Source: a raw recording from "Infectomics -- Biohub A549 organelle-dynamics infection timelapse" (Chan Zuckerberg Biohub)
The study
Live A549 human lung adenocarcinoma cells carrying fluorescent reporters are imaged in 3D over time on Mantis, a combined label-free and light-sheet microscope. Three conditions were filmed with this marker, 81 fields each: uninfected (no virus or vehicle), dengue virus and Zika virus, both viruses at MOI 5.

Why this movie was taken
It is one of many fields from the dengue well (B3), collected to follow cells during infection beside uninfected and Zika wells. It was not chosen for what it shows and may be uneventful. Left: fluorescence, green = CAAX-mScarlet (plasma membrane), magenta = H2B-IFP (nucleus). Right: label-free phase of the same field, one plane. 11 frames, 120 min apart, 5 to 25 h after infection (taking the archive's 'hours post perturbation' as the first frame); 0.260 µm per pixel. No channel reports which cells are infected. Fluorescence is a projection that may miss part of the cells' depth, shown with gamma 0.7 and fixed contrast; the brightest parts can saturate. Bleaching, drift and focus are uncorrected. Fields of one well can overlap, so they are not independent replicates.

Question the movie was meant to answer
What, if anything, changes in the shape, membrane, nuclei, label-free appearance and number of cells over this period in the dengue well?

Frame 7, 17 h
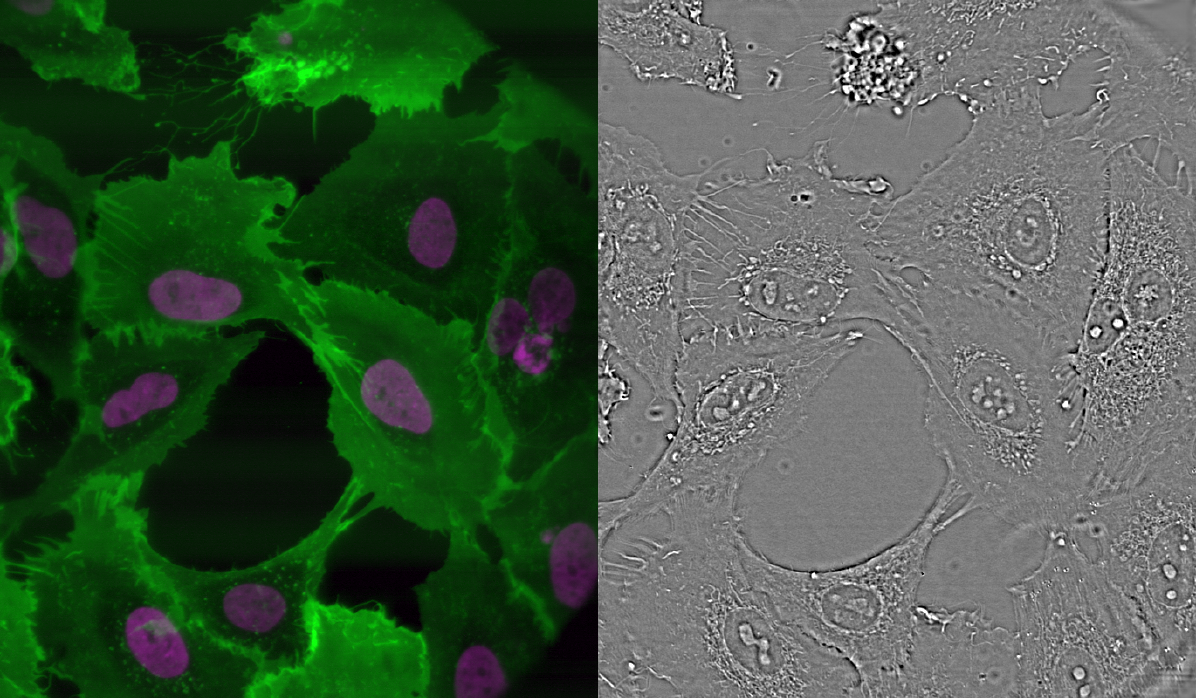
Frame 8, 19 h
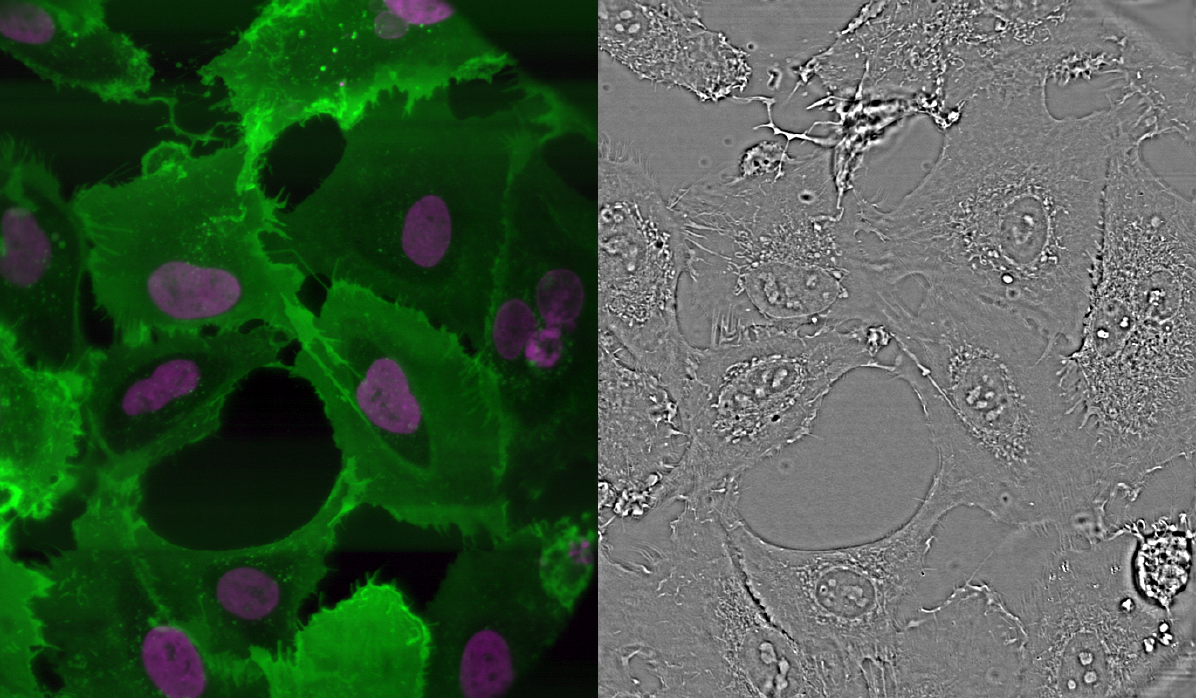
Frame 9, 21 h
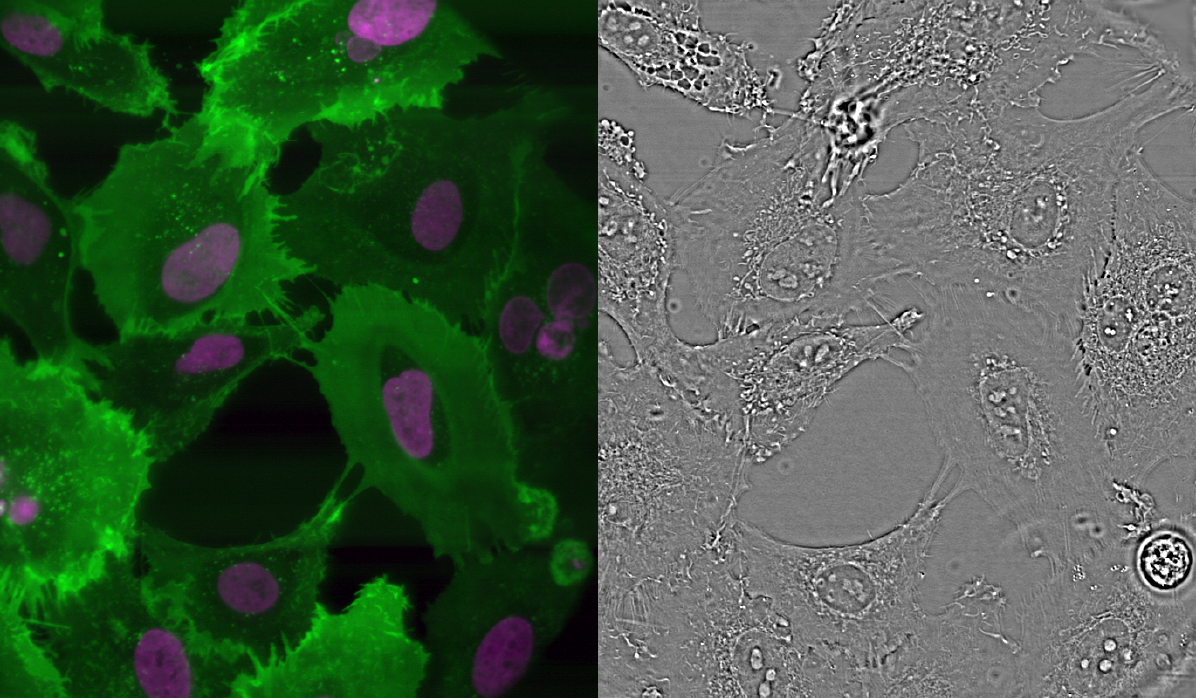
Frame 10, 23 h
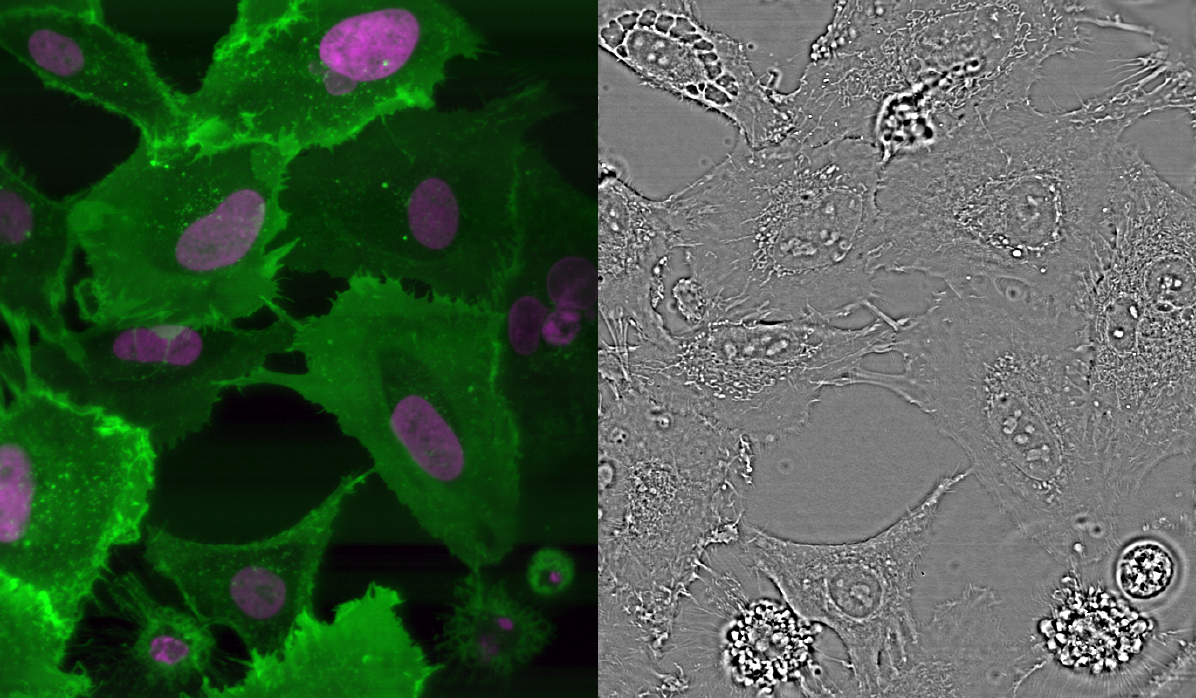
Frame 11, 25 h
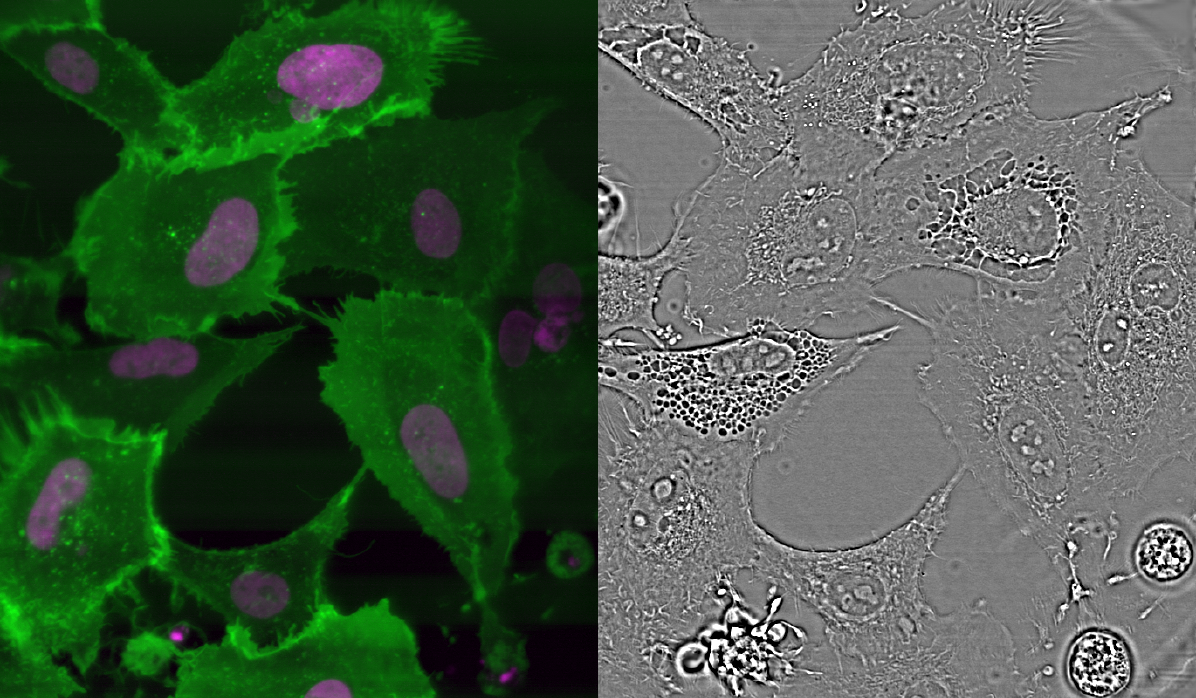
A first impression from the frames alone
Abrupt late cytoplasmic vacuolation in three separate cells while their nuclei stay intact. Seen: phase shows round vacuoles packing the upper-left cell at 21 and 23 h. Two more cells fill between 23 and 25 h, having looked only granular before. All three stay spread with smooth nuclei, and CAAX does not clearly outline the vacuoles. Known: Zika makes ER-derived vacuoles, and dengue remodels the ER. Inference: swollen ER or late endosomes, possibly marking infected cells in a movie with no infection reporter. Onset is all-or-none per cell within one 2 h interval, which suggests a threshold event rather than gradual stress.

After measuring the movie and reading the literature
Late sudden vacuole filling in dengue-well cells
About a day after dengue virus was added, 6 of about 48 lung cancer cells in three dengue-well fields were still spread but had filled with clear bubbles around the nucleus, most within a two-hour gap, against 0 of about 45 in two uninfected fields; whether the virus caused it is untested.

First, what could not be tested: no viral antigen, no organelle marker, no replicate well, no blind scoring. The cause is therefore open.

What is seen is solid. Three of three named cells go from granular cytoplasm to a foam of clear vacuoles packed round the nucleus: upper-left between 19 and 21 h, central and upper-right between 23 and 25 h, with none at 5-17 h. Nuclei stay smooth. The fluorescence is a projection, but the vacuoles are seen in the phase panel, a single plane. A plane could miss vacuoles lying above it, yet nucleoli and neighbours are sharp before and after, so focus is unlikely to have made them.

It repeats in two of two other dengue fields. At 25 h, 6 of about 48 nuclei in three dengue fields belong to such cells, against 0 of about 45 in two uninfected fields. Leaving out the main field, where the finding was chosen, it is 3 of about 39 against 0 of about 45, which is weak. The spot count is 105, 81 and 68 in dengue against 9 and 13 in uninfected, but it includes dying cells. The per-nucleus dark fraction overlaps: uninfected cells reach 0.091 and 0.100 at earlier frames, above the upper-right cell's 0.070. Median vacuole size did not rise in the central cell. One uninfected cell has a few large round perinuclear structures. The one Zika field shows dark holes only in rounding or dying cells, but is too small to compare.

The best guess is infection-associated vacuolation, probably swollen ER, at about 55%. Zika's ER-derived vacuoles are the nearest known case (review PMC6971992; myoblasts PMC7508361). Dengue expands the ER in living cells (PMC9640912), and dengue exposure vacuolates monocytes (PMC8121593). I found no report of this in dengue-infected A549 cells, but the main Zika paper could not be opened and the search was limited.

The main rival is a late, non-viral disturbance of this well: five of six onsets fall in the last interval across separate fields. Endosomal or macropinocytic swelling also remains open. The membrane marker does not outline the vacuoles, which is weak evidence either way. 'Threshold event' is too strong: frames 2 h apart show only onset within one interval.

Decisive tests: blind scoring of all 81 fields per condition, replicate wells, filming past 25 h, and staining for viral antigen with ER and endosome markers. There is no source paper. The observation is real; its viral cause is plausible but untested, and it would be a new case of a known flavivirus effect.

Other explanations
1. Well-specific, non-viral late stress (medium, inoculum, osmotic, temperature or light): about 35%. For: five of six onsets at 23-25 h in separate fields, one well only. Against: none in two uninfected fields on the same schedule; only some cells respond.
2. Endosomal, lysosomal or macropinocytic swelling (methuosis-like) with infection as trigger: about 30% of the infection-linked case. For: clear, rounded vacuoles of several micrometres. Against: no CAAX-positive rims seen, but probe and projection cannot exclude it.
3. Early death or uptake of debris: about 7%. For: dying cells nearby. Against: the six cells stay flat with smooth nuclei.
4. Focus or phase-reconstruction artefact: under 3%. Nucleoli and neighbours are sharp in the same frames.
5. Lipid droplets: under 5%. Expected bright in this phase; these are dark, while bright granules are seen separately in 004005.

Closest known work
Nearest opened: PMC6971992, a review describing Monel et al. 2017: Zika causes extensive ER-derived vacuoles by time-lapse and EM, ending in paraptosis-like death. Same: vacuole-filled cells in a flavivirus infection. Differs: Zika, organelle identified. Left as new: a label-free time course in dengue-well A549 cells, if viral.
PMC5470047 (Monel et al.): tried, not in the open collection, so whether it tested dengue or A549 is unchecked.
PMC7508361 (opened): Zika-infected human myoblasts, paraptosis-like vacuolation by EM at 48 h. Differs: virus, cell.
PMC8121593 (opened): dengue exposure vacuolates blood monocytes at 24 h (82.5% against 24.1% mock), associated with TNF-alpha. Differs: phagocytes, stained smears.
PMC9640912 (opened): live ER reporter in dengue-infected U2OS; signal shift from about 8 h, half maximum about 14 h, with ER expansion. Differs: passages read do not describe large vacuoles.
PMC11496782 (opened in part): label-free phase of JEV-infected Vero cells; no vacuole passage returned.
Abstract only: PMC1082913, huge vacuoles in dengue-exposed monocytes within hours; PMC11581322, transient vacuolation by BK polyomavirus; PMC9267113, drug-induced methuosis in A549.

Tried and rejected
Focus or brightness artefact: rejected. Automatic rimmed-spot count at frame 11: dengue 105, 81, 68; uninfected 9, 13; Zika 19; dying cells also score, so it is not a cell count. Per-nucleus dark fraction: overlaps between conditions at earlier frames, so not used as a classifier. Median vacuole size: no rise in the central cell. Sparseness as cause: not supported. CAAX outlining: none detected. Dropped from the first version: reversal in the upper-left cell (dark fraction 0.090, 0.111, 0.084, but the cell is cut by the image edge) and 'more than Zika'. Output of a check was cut before the last Zika frames and the hand-tracked traces, so neither is quoted. Opening limit (5 movies) reached.

